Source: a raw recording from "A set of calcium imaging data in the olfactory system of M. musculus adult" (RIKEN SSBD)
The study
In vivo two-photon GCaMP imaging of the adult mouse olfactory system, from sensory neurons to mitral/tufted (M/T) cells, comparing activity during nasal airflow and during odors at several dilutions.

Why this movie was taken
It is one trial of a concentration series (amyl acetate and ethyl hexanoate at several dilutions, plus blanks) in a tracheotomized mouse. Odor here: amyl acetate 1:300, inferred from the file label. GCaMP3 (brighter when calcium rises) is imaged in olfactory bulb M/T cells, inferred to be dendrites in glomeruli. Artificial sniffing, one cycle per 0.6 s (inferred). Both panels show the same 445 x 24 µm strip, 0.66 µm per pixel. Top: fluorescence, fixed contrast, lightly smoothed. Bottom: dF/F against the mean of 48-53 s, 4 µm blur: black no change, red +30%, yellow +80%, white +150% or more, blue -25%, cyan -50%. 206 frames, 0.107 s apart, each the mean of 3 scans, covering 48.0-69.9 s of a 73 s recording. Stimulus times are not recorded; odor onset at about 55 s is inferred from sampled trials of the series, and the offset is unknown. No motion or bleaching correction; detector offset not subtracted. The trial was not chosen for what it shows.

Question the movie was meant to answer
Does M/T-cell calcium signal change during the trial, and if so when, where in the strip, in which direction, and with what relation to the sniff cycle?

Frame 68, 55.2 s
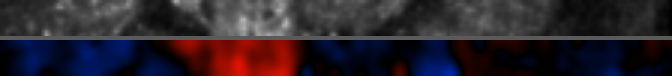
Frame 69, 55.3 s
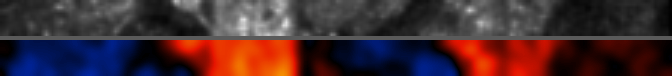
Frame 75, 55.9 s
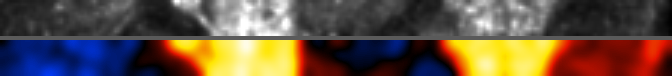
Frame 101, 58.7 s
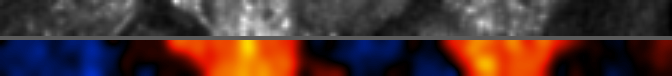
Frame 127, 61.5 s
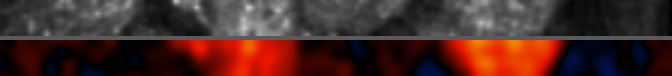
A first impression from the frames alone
A glomerulus never clearly excited by the odor loses its airflow rhythm during odor and then answers each sniff more strongly for at least 7 s. Seen: its rhythm shrinks to about a third near 56-58.7 s with little change in mean, partly recovers from 59 s, then crests at +17-22% from 61.9 s, still present at 67.3 and 68.0 s. Spill from the first responder cannot explain these crests, because the territory stayed near baseline when that neighbour was at +125%. The notes report recurrence at other dilutions and with ethyl hexanoate but not in the blank. Inference: odor gates airflow drive, by lateral or presynaptic inhibition followed by rebound, or by an action on its own sensory neurons. Loss of rhythm without a matching fall in mean would be missed by an analysis of mean dF/F.

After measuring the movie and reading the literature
Odor silences a glomerulus, which then rebounds
In one smell-processing unit of one mouse's brain, odor nearly switched off the response to each sniff and lowered activity in all four odor trials, and after the odor apparently ended activity rose above its starting level, which did not happen to the same degree in the single no-odor trial.

Two parts of the reader's claim came out against it. The mean does fall during odor, and the larger response to each sniff does not last 7 s in this trial. Cause could not be tested: no glutamate imaging, inhibitor, structural channel or stimulus record exists here.

What is seen is a glomerulus that brightens and dims with every sniff, by about 11%. At odor onset this rhythm falls to 3%, then recovers to 6.8% late in the odor. Loss of rhythm appears in 4 of 4 odor trials (two odors, four odor-dilution combinations) and 0 of 1 blank. In the core of the glomerulus the mean falls with it, to the between-sniff trough in this trial and below the trough in the other three. The flat mean is confined to the border beside a strongly excited neighbour, where spilled light fits but is not proven.

Around 61.8 s, as odor drive elsewhere ends, the rhythm returns on a raised mean, +17% then +15%. Of 18 blocks tiling the glomerulus, 15 show loss, raised mean and a larger early rhythm; in the blank 0 of 18 do. The amplitude is 1.30 times baseline for 4 s, then 1.06 with an interval including 1; the late rise holds in 3 of 4 odor trials.

Several measurements weaken the overshoot. The blank itself rises about 5%. Neighbour spill could add up to 4.9 points and about a third of the extra amplitude. In amyl acetate 1:100 the two together could explain most of it. Percentages also depend on the unknown detector offset, though the ratios do not. Frame averaging, motion, saturation and duplicated frames cannot make the pattern.

The best explanation is odor-evoked suppression of activity driven by airflow, followed by rebound. Suppression is the firmer half. Less sensory input and inhibition from neighbouring glomeruli both remain possible. Partial recovery tracks the first responder's decline with amyl acetate, which suits inhibition, but not with ethyl hexanoate. Residual odor is weakened because after ethyl hexanoate the driven left glomerulus drops below baseline while this one overshoots.

The nearest known result is PMC3578271: juxtaglomerular neurons inhibited by odor, with rebound in 4 of 7. What is left as new is a sniff-by-sniff view in one M/T glomerulus of one mouse. The first responder's rhythm also grows after odor in 4 of 4 odor trials, but other glomeruli do not share this. The probable source, Iwata 2017, could not be read.

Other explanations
1. Motion or focus. Sniff-frequency motion is negligible and the blank keeps its rhythm. No reference channel, so slow focus drift could carry part of the mean overshoot (blank +5.4%). About 5% for loss of rhythm, 15% as a major part of the overshoot.

2. Neighbour spill. Regression near the border gives an upper bound of 4.9 points of overshoot if the same coefficient applied to the core (Aa 1:300; 2.9, 5.1 and 1.7 in the others). Because the neighbour's own rhythm doubles, spill could also supply about 1 of the 3 points of added amplitude (arithmetic). It cannot make the loss or the fall. It is not the whole overshoot: neighbour +133% went with -13%, +60% with +17%. In Aa 1:100, drift plus spill could account for most of the overshoot. About 8% as the whole cause.

3. Residual odor after offset. For: second responder stays high to about 62.5 s in Aa 1:100 and 1:300; PMC6597857 warns of incomplete clearance. Against: in Ehx the left glomerulus drops below baseline while Mid overshoots. No dilution low enough to mimic residue was opened. About 15%.

4. Valve or flow change. The blank's right glomerulus responds in the stimulus window (+49%) while Mid does not lose its rhythm, so this is unlikely, about 5%. The blank is not inert, and there is only one.

5. Shared post-odor gain. First responder's rhythm after odor is 1.76-2.43x in 4 of 4 odor trials, 0.96 in the blank. Against a global change: after Ehx the left glomerulus is at 0.14-0.28x; the right one is at 0.56-1.18x across odor trials. About 20%, overlapping with rebound.

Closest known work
Nearest: PMC3578271 (Homma 2013; opened by keyword passages). In mouse juxtaglomerular neurons odor inhibited firing (median decrease 88%) with a calcium decrease, and 4 of 7 cells rebounded above prestimulus rate after odor. Left as new here: the same sequence in an M/T glomerulus, resolved per sniff under artificial sniffing, in one field of one mouse.

PMC8059884 (opened by passages): M/T suppression nearly always matched by reduced glutamate. Same: suppression in M/T glomeruli. Differs: no post-odor overshoot in the passages read.

PMC6597857 (opened by passages): cites about a third of M/T cells suppressed, more at 2 Hz artificial inhalation (Economo 2016, not opened); notes odor-clearance transients. Differs: 0.25 Hz inhalation.

PMC11908152 (opened by passages): M/T glomeruli suppressed more as excitation elsewhere grows. Differs: awake; post-odor period not found in the passages.

PMC13116878 (opened by passages): basal glomerular activity, partly airflow-driven, allows decreases. Differs: no sniff-cycle analysis of suppression in the passages.

PMC7335155 (opened): antagonism in sensory neurons; mixtures only.

PMC3610170 and PMC7378796 (opened): sniff-locked activity; the former warns that sniff bursts at odor offset can mimic responses in awake mice.

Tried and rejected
Whole-ROI mean as evidence of unchanged mean: rejected. That spill is what hides the fall near the border fits the regression (coefficient 0.065), but less-suppressed tufts there are not excluded. My earlier statement that amplitude/mean barely changes: withdrawn; early after odor it is 11-24% above pre in 4 of 4 odor trials, 6% below in the blank. My earlier statement that spill cannot explain any of the overshoot: withdrawn. Motion at sniff frequency, duplicate frames, saturation and frame averaging: rejected as causes. Left glomerulus as a clean control: rejected, it dips 10-15% in the blank. Color-panel decoding: tried; signs agree, sizes are smaller (mean -8.3 then +10.5%) and ratios are 0.30, 1.16 and 0.97, but my red and blue anchors disagree, so it is only a check. One script ended with a print error after its main results; that last part was rerun.

